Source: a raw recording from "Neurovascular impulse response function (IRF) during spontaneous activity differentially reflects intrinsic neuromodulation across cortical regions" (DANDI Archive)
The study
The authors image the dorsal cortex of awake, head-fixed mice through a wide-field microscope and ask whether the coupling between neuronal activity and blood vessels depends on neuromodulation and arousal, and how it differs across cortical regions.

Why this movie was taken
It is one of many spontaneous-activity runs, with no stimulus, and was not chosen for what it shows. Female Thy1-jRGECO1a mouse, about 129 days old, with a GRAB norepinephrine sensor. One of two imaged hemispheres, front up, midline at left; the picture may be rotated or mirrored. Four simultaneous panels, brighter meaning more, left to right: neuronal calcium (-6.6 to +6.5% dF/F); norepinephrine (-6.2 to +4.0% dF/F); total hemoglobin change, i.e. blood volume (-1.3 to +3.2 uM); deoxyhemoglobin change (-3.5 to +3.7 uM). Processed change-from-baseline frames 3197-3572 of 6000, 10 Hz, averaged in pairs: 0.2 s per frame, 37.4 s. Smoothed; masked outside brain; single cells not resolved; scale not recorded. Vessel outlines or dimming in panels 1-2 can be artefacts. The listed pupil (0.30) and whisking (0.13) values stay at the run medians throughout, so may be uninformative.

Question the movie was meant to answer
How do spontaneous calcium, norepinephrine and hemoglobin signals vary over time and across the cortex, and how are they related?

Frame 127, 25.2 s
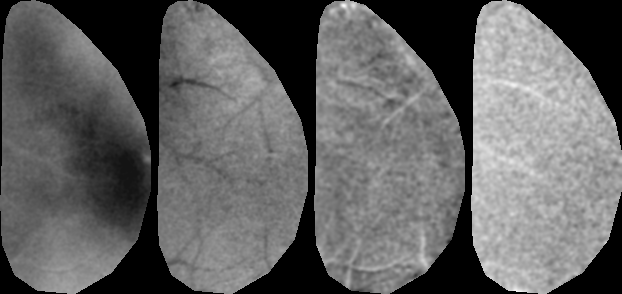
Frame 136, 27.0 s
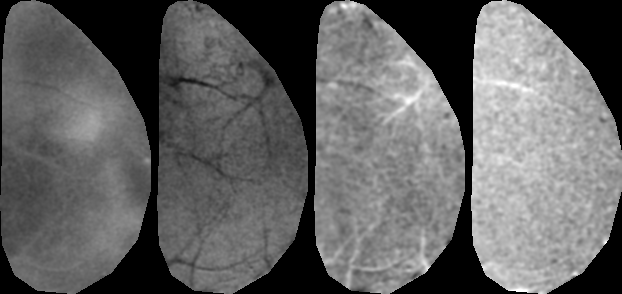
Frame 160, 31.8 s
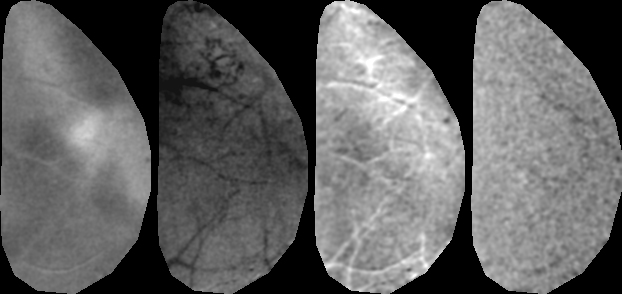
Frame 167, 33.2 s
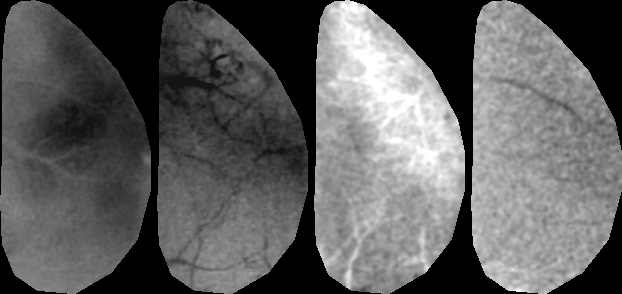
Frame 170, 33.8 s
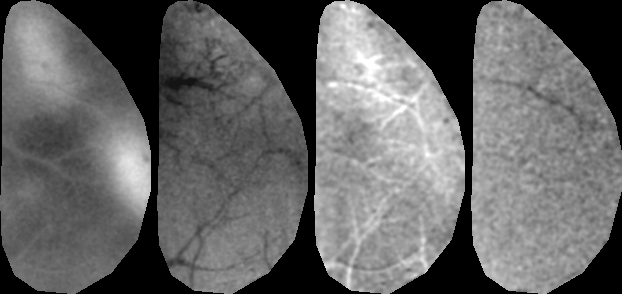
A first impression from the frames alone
A burst with little volume response is followed by oxygen-rich venous blood from the same side, suggesting flow rose without volume. The 27.8 s lateral burst was listed as drawing little volume. At 28.8 s, however, the close-up shows the curved lateral tributary of the mid-hemisphere vein with less deoxyhemoglobin than the surrounding tissue, and lateral tissue is also low. A similar lateral vein segment turns oxygen-rich at 8.4 s after a burst that did raise volume. Inference: coupling may not have failed at 27.8 s but appeared as faster flow or shorter transit, so volume alone underestimates it. Against this, deoxyhemoglobin was falling across the whole hemisphere then.

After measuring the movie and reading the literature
Oxygen-rich vein after burst needs no hidden flow
In one event a side vein turned oxygen-rich about a second after a brief burst of firing, but local blood volume rose slightly as expected and the other four measured vein segments were losing deoxyhemoglobin too, so the movie gives no good evidence that flow rose without volume, although flow itself was never measured.

When cortex fires, arterioles normally dilate, volume rises, and more oxygen arrives than is used, so draining veins turn oxygen-rich. The first reader proposed that after one burst flow rose without volume. Flow, breathing and systemic oxygen were not recorded, so that mechanism cannot be tested directly here.

The vein event is seen once. After a lateral burst at 27.8 s the lateral tributary has about 0.7-0.8 uM less deoxyhemoglobin than its flanks at 28.8-29.2 s. Relative to the hemisphere this is among the clip's largest falls, and it is already there before the frames with most edge motion.

The vein was not alone. All 5 of 5 measured vein segments lost deoxyhemoglobin, 1.3 to 2.3 uM, and lateral tissue fell no more than the hemisphere, though two more medial regions that contain the vein fell 0.24-0.36 uM more. Of 9 tributary drops in this mouse's two runs, 4 had no clear preceding lateral burst. Both of the first reader's refuting conditions are therefore partly met.

Nor was volume missing. Uncorrected lateral volume hardly changed, as the reader saw, because it had risen with the whole hemisphere before the burst. With the hemisphere removed it rose in 5 of 5 lateral regions, and the burst ranks 4th of 9 for excess volume. The rise, 0.35 uM, is close to the 0.29 predicted from calcium. That prediction is strong here (r 0.94, above all 35 shifted nulls) but weaker in the mouse's other run (0.48), and shared optical processing may contribute to it.

Evidence against my reading remains. The tributary darkens a frame or two before other veins, lies about 2 z below model predictions, and is specific at the 3rd percentile in one of four windows. A drop at 24.0 s was also tributary-specific after a small burst with little volume. These allow a minor flow component.

Across six movies, local calcium improved prediction of vein oxygenation by more than 0.05 R2 in 2 of 24 segments, and 18 of 24 fell more after high-volume bursts, 6 the other way. Burst counts are small and segments are not independent.

The nearest paper opened, PMC6893036, reports oxygenation changes without local dilation; global and local components are also known. The archive abstract does not mention this event and the full paper was not found. I judge it an ordinary local response on a global fall in deoxyhemoglobin; what causes the global part is untested.

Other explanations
1. Flow up without volume (about 6%). For: tributary early and deep; raw HbT flat; the 24.0 s drop. Against: local volume rose in 5 of 5 ROIs; calcium adds over 0.05 R2 in only 2 of 24 segments; 18 of 24 segments fall more after high-volume bursts. Needs a flow measurement; cannot be run.
2. Flow and volume both rose, with oxygen supply exceeding demand. This is part of the best explanation and may produce the early tributary lead (about even odds). Untested.
3. Systemic, respiratory or arousal change as the main cause of the shared fall (about 25%, overlapping the best explanation, which does not name the cause of the global part). For: hemisphere-wide; at 13.6 s 5 of 5 segments fell after low lateral calcium. Against: tributary lead at 28.8 s. Untested.
4. Image motion at vessel edges as main cause (about 8%). For: edge component at frames 140-142 and 146-147. Against: dip already present at frame 145 and mainly one-sided in profile.

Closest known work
Nearest: PMC6893036 (passages opened). Same: oxygenation rises in cortex without local vasodilation in awake mice, tied to respiration and systemic oxygen. Differs: locomotion, not a single vein after a burst. What is left as new: only a possible early, slightly deeper tributary response in one event.
PMC4922613 (passages opened): local plus large global hemodynamic component in awake mouse cortex. Differs: visual stimuli, no venous HbR.
PMC10592480 (passages opened): Thy1-jRGECO1a wide-field; HbT and HbO rise and HbR falls with activity, about 1.5 s lag. Differs: regions, not tributaries.
PMC11177117 (passages opened): similar imaging system; states that supply exceeds demand and oxygenation rises. Differs: methods paper, ACh sensor.
PMC11931294 (passages opened): locomotion lowers HbT early in draining veins. Differs: volume decrease, not oxygen-rich drainage.

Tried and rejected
Tributary models from HbT, calcium and other veins: residual about -2 z, but before/after contrasts are 16th-31st percentile except one window at the 3rd; a single event chosen after viewing, so not accepted as flow. Burst sorting in 24 segments: mixed. Excess-only models of the tributary fail in the same-mouse run (R2 below 0). Lags: mid trunk 0.2 s after the tributary, frontal lateral 0.2 s before, others 0; at the frame limit.
Could processing make it? Pair averaging makes one frame 0.2 s, so the lead is only one or two frames. Smoothing (1.5 px) blurs vein into flank. HbT and HbR are computed from the same reflectance images, and calcium correction may use them (inferred from similar published systems), so part of the r 0.94 could be shared processing; time-shift nulls do not exclude that. The 37.4 s excerpt limits bursts and removes slow context. Contrast scaling clips under 0.4% of pixels at either end. None would by itself draw a vein-shaped dip.

